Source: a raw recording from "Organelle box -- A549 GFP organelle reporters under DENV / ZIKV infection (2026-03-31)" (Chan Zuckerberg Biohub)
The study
Live A549 human lung adenocarcinoma cells, each well carrying one GFP-tagged organelle marker, were imaged in 3D every 6 h on a spinning-disk confocal: two uninfected wells, one Dengue-infected and one Zika-infected. The archive says filming began a few hours after virus was added to the infected wells and gives no dose.

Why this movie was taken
It is one of 17 uninfected control fields with this marker (wells A2 and B2), for comparison with 9 Dengue and 9 Zika fields; it comes from well A2 and was not chosen for what it shows. Left panel: GFP-TOMM20, a mitochondrial outer membrane marker, as a maximum projection that may not span the cells' whole depth (gamma 0.7, fixed contrast; brightest parts can saturate). Right panel: label-free phase of the same field, one plane. There is no nuclear, membrane or infection channel. Four frames, at 0, 6, 12 and 18 h after the first; 0.352 µm per pixel. Cells can move, divide or detach unseen between frames. Bleaching, drift and focus are uncorrected. Fields of one well may overlap and are not independent replicates.

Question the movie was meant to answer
Without virus, what do the mitochondrial marker's distribution and brightness, and the cells' number, shape and arrangement, look like over 18 h, and does anything change?

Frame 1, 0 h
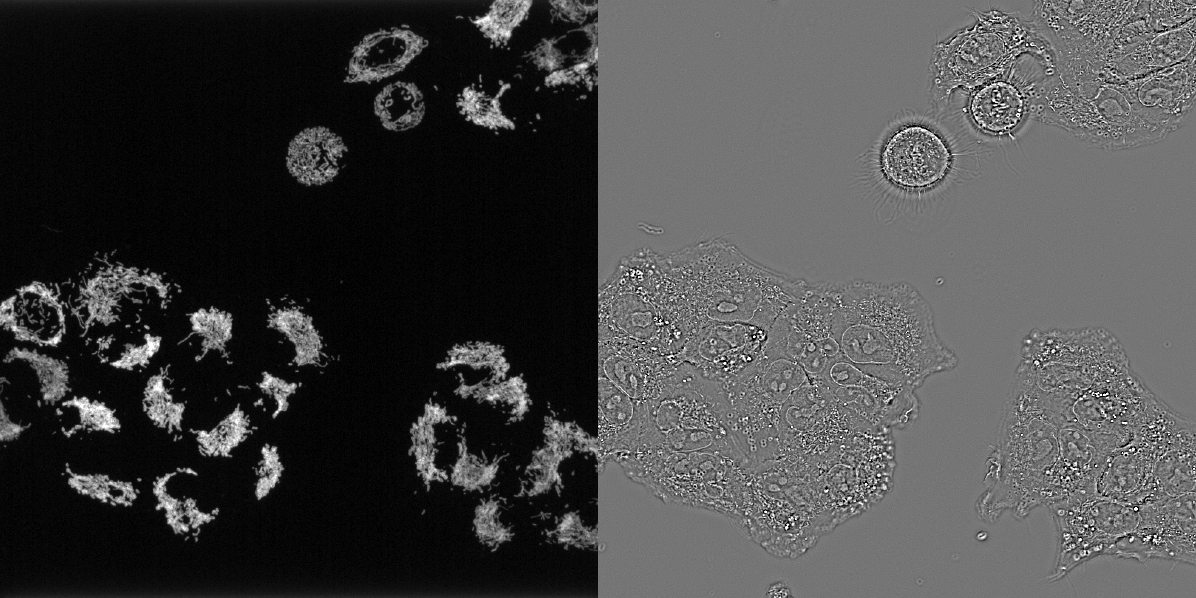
These A549 cells are lung epithelial tumour cells that grow as flat, cohesive islands, spreading thin lamellae where an island meets bare substrate. GFP-TOMM20, a subunit of the import receptor complex, outlines the mitochondrial outer membrane. It therefore reports where mitochondria lie and how they are shaped, but not their membrane potential or respiration. In mammalian cells generally, motors on microtubules position mitochondria, while fusion and fission set their length. Dengue and Zika alter mitochondrial dynamics, with fragmentation or elongation reported depending on the cell type and study [PMC7785723], so this uninfected field shows how much change growth, migration and division produce on their own.

At the start, most cells gather their mitochondria beside the nucleus, often as a one-sided crescent that probably follows the microtubule-organising centre. A few, including one at the upper island's tip, ring the nucleus instead. The lamellae hold few. Short rods and tubules dominate, with longer threads in a few spread cells, and marker brightness differs up to about twofold between flat neighbours. Phase shows intact nuclei with nucleoli and many granules or vesicles in the cytoplasm.

Two cells near the upper island have rounded up, most likely in mitosis. Both are ringed by fine fibres, probably the retraction fibres that hold a mitotic cell to its substrate. The smaller one shows a plate-like band across its middle in phase, flanked by clearer zones and matched by a gap in the mitochondria, probably chromosomes on a spindle. Discrete mitochondria fill the rest of both cells and look about half as bright as in a flat neighbour, perhaps because they are spread through a taller cell than the projection captures.

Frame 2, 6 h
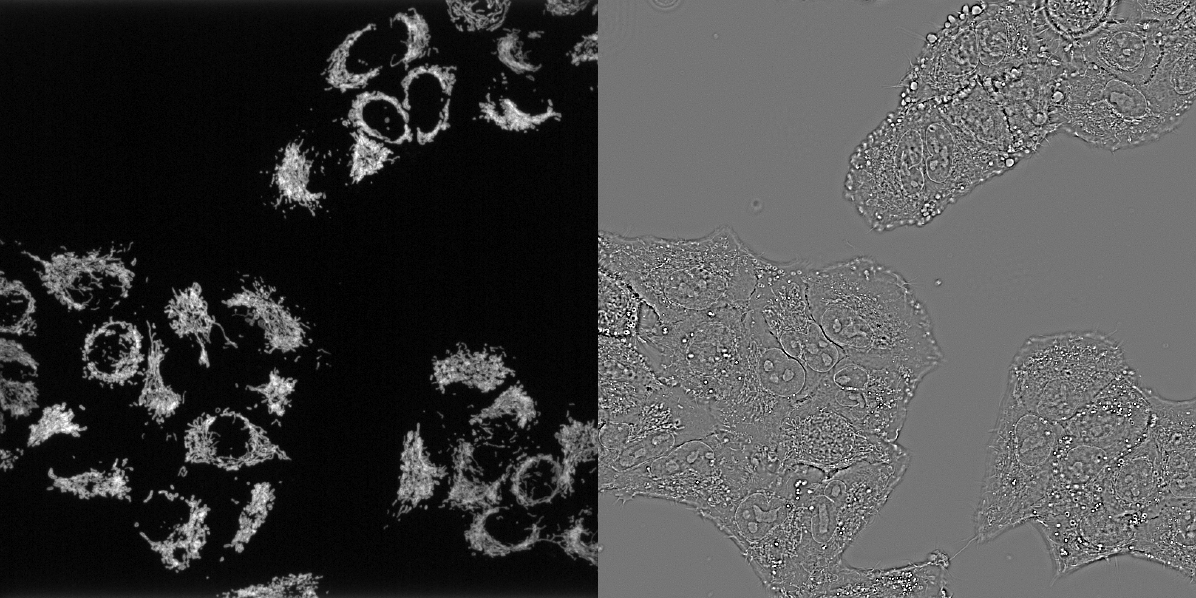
The two rounded cells beside the upper island have most likely completed mitosis and respread, which makes detachment the less likely reading. Neither remains round, and the island's tip now holds six mitochondrial networks where there were three. The six form three adjacent pairs: two flat cells with matching nuclei at the very tip, two thicker cells with mitochondrial rings behind them, and a third pair where the ringed cell lay at 0 h. Three divisions would explain this, although the 6 h gap hides them and migration could have added cells. Bright round bodies now bead the free edges and contacts of these cells, some projecting past the outline, so they may be surface blebs left by incomplete respreading rather than internal vesicles. Another cell at the top edge is now rounded, and a thick, sharply outlined one has contracted at the edge of the lower-left island, so division probably continues.

In the lower-left island, several cells have reshaped their networks. One compact crescent appears to have opened into long tubules encircling the nucleus, and another ringed network surrounds a faint nucleus. Both cells look granular in phase, so this may be thickening or growth before division rather than spreading. A third network has stretched into a column. Neighbours keep short rods and one-sided crescents, so there is no uniform shift. GFP-TOMM20 brightness stays broadly similar in flat cells, giving no sign of a large change in mitochondrial mass per cell.

A new cell has pushed in from beyond the field below, and a fine thread already runs from it to the lower-right island.

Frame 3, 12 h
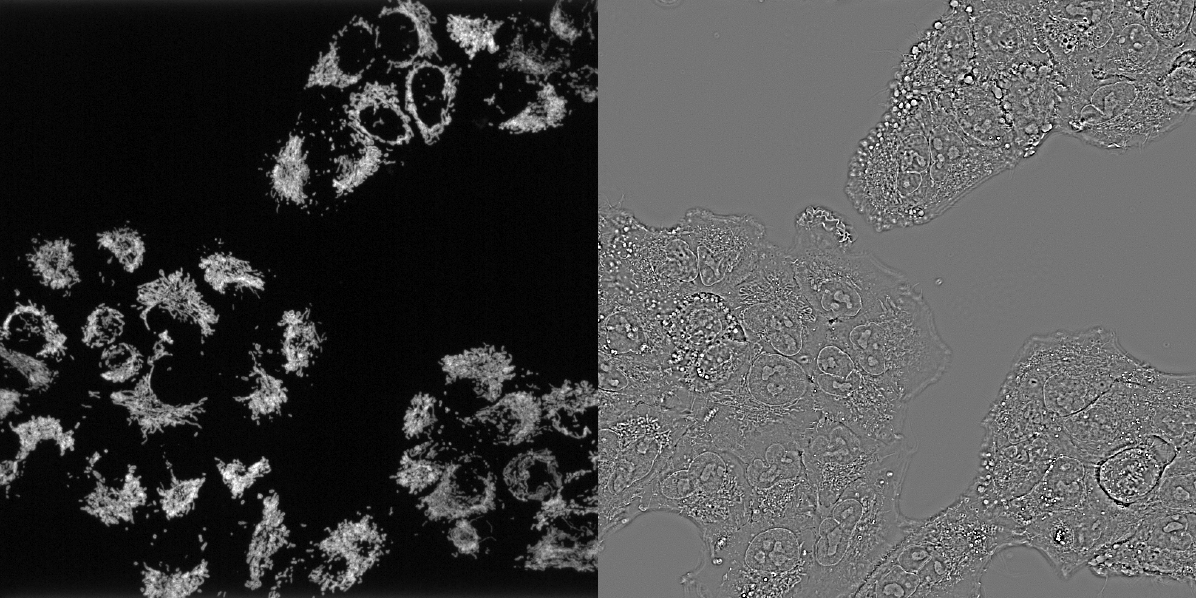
The uninfected islands keep growing by division and migration, while individual cells remodel their mitochondria without a common trend. In the lower-left island, two small, compact cells with partial mitochondrial rings now sit side by side near where a single ringed cell lay at 6 h. Phase shows this pair still thick, granular and beaded at its edge, so they are probably recent daughters not yet fully spread. The encircling network seen at 6 h is also gone, and two compact networks beside similar lobed nuclei lie close to its place, so that cell has probably divided too. In the lower-right island, the ringed cell of 6 h has become sharply outlined and round, about 22 µm across. Its mitochondria are looser and its nuclear outline is no longer clear, so it is probably entering mitosis. The cell rounded at the top edge at 6 h is no longer round there, while another with a sharp, dark outline is cut by the field's edge beside the upper island.

The cell that entered from below now fills the former gap and joins the two lower islands. Long tubules curve around one large nucleus, about 20 µm across, probably along microtubules. This nucleus lay beside the column-like network at 6 h, so the column has probably spread around it. Most neighbours hold short-rod clusters, and marker brightness in flat cells stays similar. At the lower-left island's upper edge, a rounded lobe with wrinkled, bright folds and no clear TOMM20 signal is probably a ruffling or withdrawing lamella, although a cell fragment remains possible.

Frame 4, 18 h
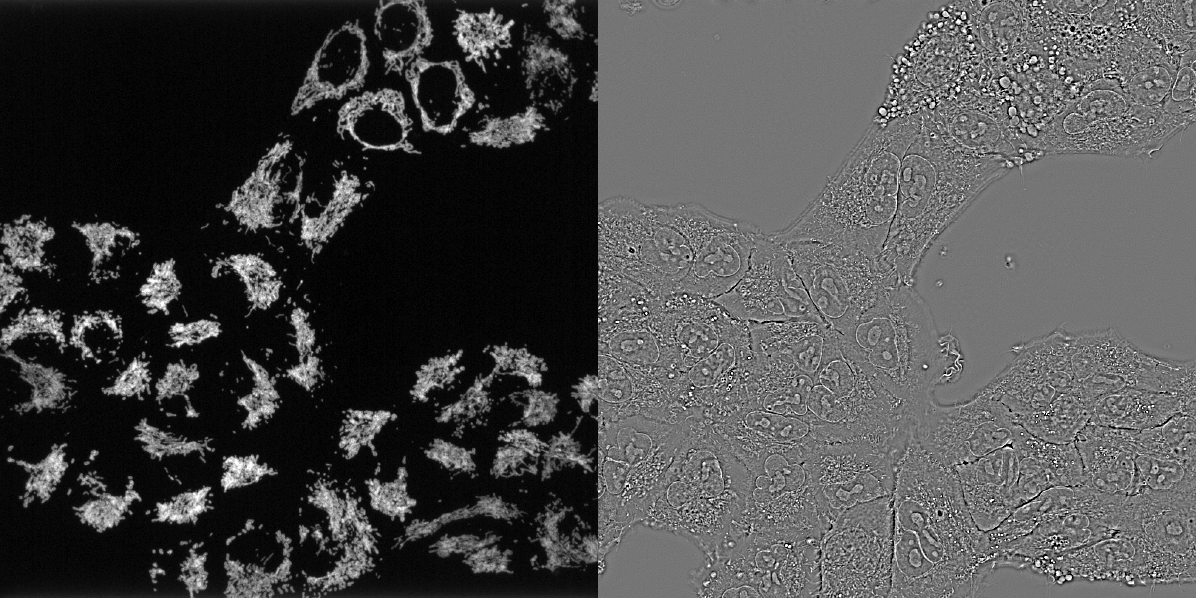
Spreading and migration have merged the islands into one nearly continuous sheet around the remaining bare substrate, and cells now cover about 70% of the field against roughly half at the start. The paired cells at the upper island's tip have stretched down to the lower-left island, their mitochondria moving with them. As they stretched, their beaded edges became smooth. The two lower islands now meet across a broader front. Sharp, straight borders mark many cell contacts, probably as crowded neighbours press together.

The suspected mitotic cell in the lower-right island has most likely divided: near its place two abutting nuclei, each with nucleoli and its own compact mitochondrial cluster, lie side by side, though the 6 h gap hides the event. In the lower-left island, the small pair has probably flattened in place. Two adjacent, clearly outlined nuclei lie there, one still partly ringed by mitochondria and the other beside a compact cluster, as expected of daughters finishing their spread. The large nucleus of 12 h is gone. Smaller nuclei lie near its place, one beside long parallel tubules, so that cell may also have divided, but rearrangement cannot be excluded.

Four upper-island cells hold mitochondria in rings around their nuclei, and refractile bodies of unknown identity are now more numerous along their edges and contacts. These cells have stayed thick while the tip cells flattened. Elsewhere crescents and clusters persist. Marker brightness per mitochondrial area stays similar, so over 18 h the field shows growth and local remodelling without a uniform mitochondrial shift.

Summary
A549 cells grow as cohesive islands that crawl, spread and divide. GFP-TOMM20 shows where their mitochondria lie and how they are shaped, but not their function. In other cells, microtubule motors position mitochondria, and fusion and fission set their length; neither was tested here.

At 0 h three islands were separate, most cells held perinuclear crescents, and two cells were rounded, probably in mitosis. By 6 h neither was round, and three adjacent pairs of cells occupied the upper island's tip. Further cells rounded at 6 and 12 h, and cells with mitochondrial rings at 6 h were followed by adjacent pairs in the lower-left island by 12 h and the lower-right by 18 h, so division probably continued, always hidden between frames. A cell entering from below sent a thread to the lower-right island at 6 h and joined the two lower islands by 12 h. By 18 h two stretched cells had joined the upper island to the lower-left one, forming a nearly continuous sheet around the remaining bare substrate, while refractile bodies multiplied along thick cells in the upper island.

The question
Mostly answered for this field. Without virus, mitochondria stay mostly perinuclear in crescents, clusters or rings, with varied tubule length. Mean marker brightness within the mitochondrial area changes by under 4% across the four frames, and few pixels saturate; bleaching and focus remain uncorrected. Rounded cells look about half as bright as a flat neighbour, perhaps because the projection misses part of their depth. Cell arrangement changes most: cells cover about 48% of the field at 0 h and 70% at 18 h, distinguishable mitochondrial clusters rise from roughly 30 to the mid-40s, and total marker signal rises about 1.6-fold. Signal and cluster number thus rise nearly together, as expected if cells multiply with little change in marker per cell. Cells entering the field and uncertain cluster boundaries prevent a true cell count. Three other uninfected fields, one from this well and two from the second, also gained cell cover and mitochondrial area at steady brightness. Individual networks remodel without a uniform shift. With no nuclear marker and no infected comparison, this is a baseline that cannot identify viral effects.

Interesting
1. Rings and beaded edges go with thick cells. Upper-island cells keep mitochondrial rings from 6 to 18 h while refractile bodies bead their margins and contacts; the tip cells that flatten lose the beads. Another uninfected field shows beaded, thick cells with rings, one pair flattening within 6 h and losing most beads. Poor spreading may explain both, with mitochondria pressed around a tall nucleus and excess membrane held in blebs; vesicle storage or stress could also contribute. The association is fairly clear, the cause a guess. Membrane, lipid-droplet and lysosome dyes with full-depth 3D imaging could test it.

2. Two cells bridge the islands. At 18 h they are elongated between smooth, concave free edges, with mitochondria carried along. This could indicate tension across the bridge, perhaps from actin cables. The shape is clear, the tension only plausible. Actin imaging, laser cutting and myosin inhibition could test it.

3. A ring may precede division. A ringed cell at the upper tip at 0 h, two in the lower-left island and one in the lower-right at 6 h were each followed by an adjacent pair, the last after rounding. Cells enlarging before mitosis might spread mitochondria around the nucleus. Confidence is low to moderate, because the pairs are matched by position and other rings persist for 12 h without division. By contrast, crowding did not clearly compact the networks: their median area in the lower-left island was about 216 µm² at 0 h and 205 µm² at 18 h. Imaging every 10 minutes with a nuclear or cell-cycle marker could settle both.

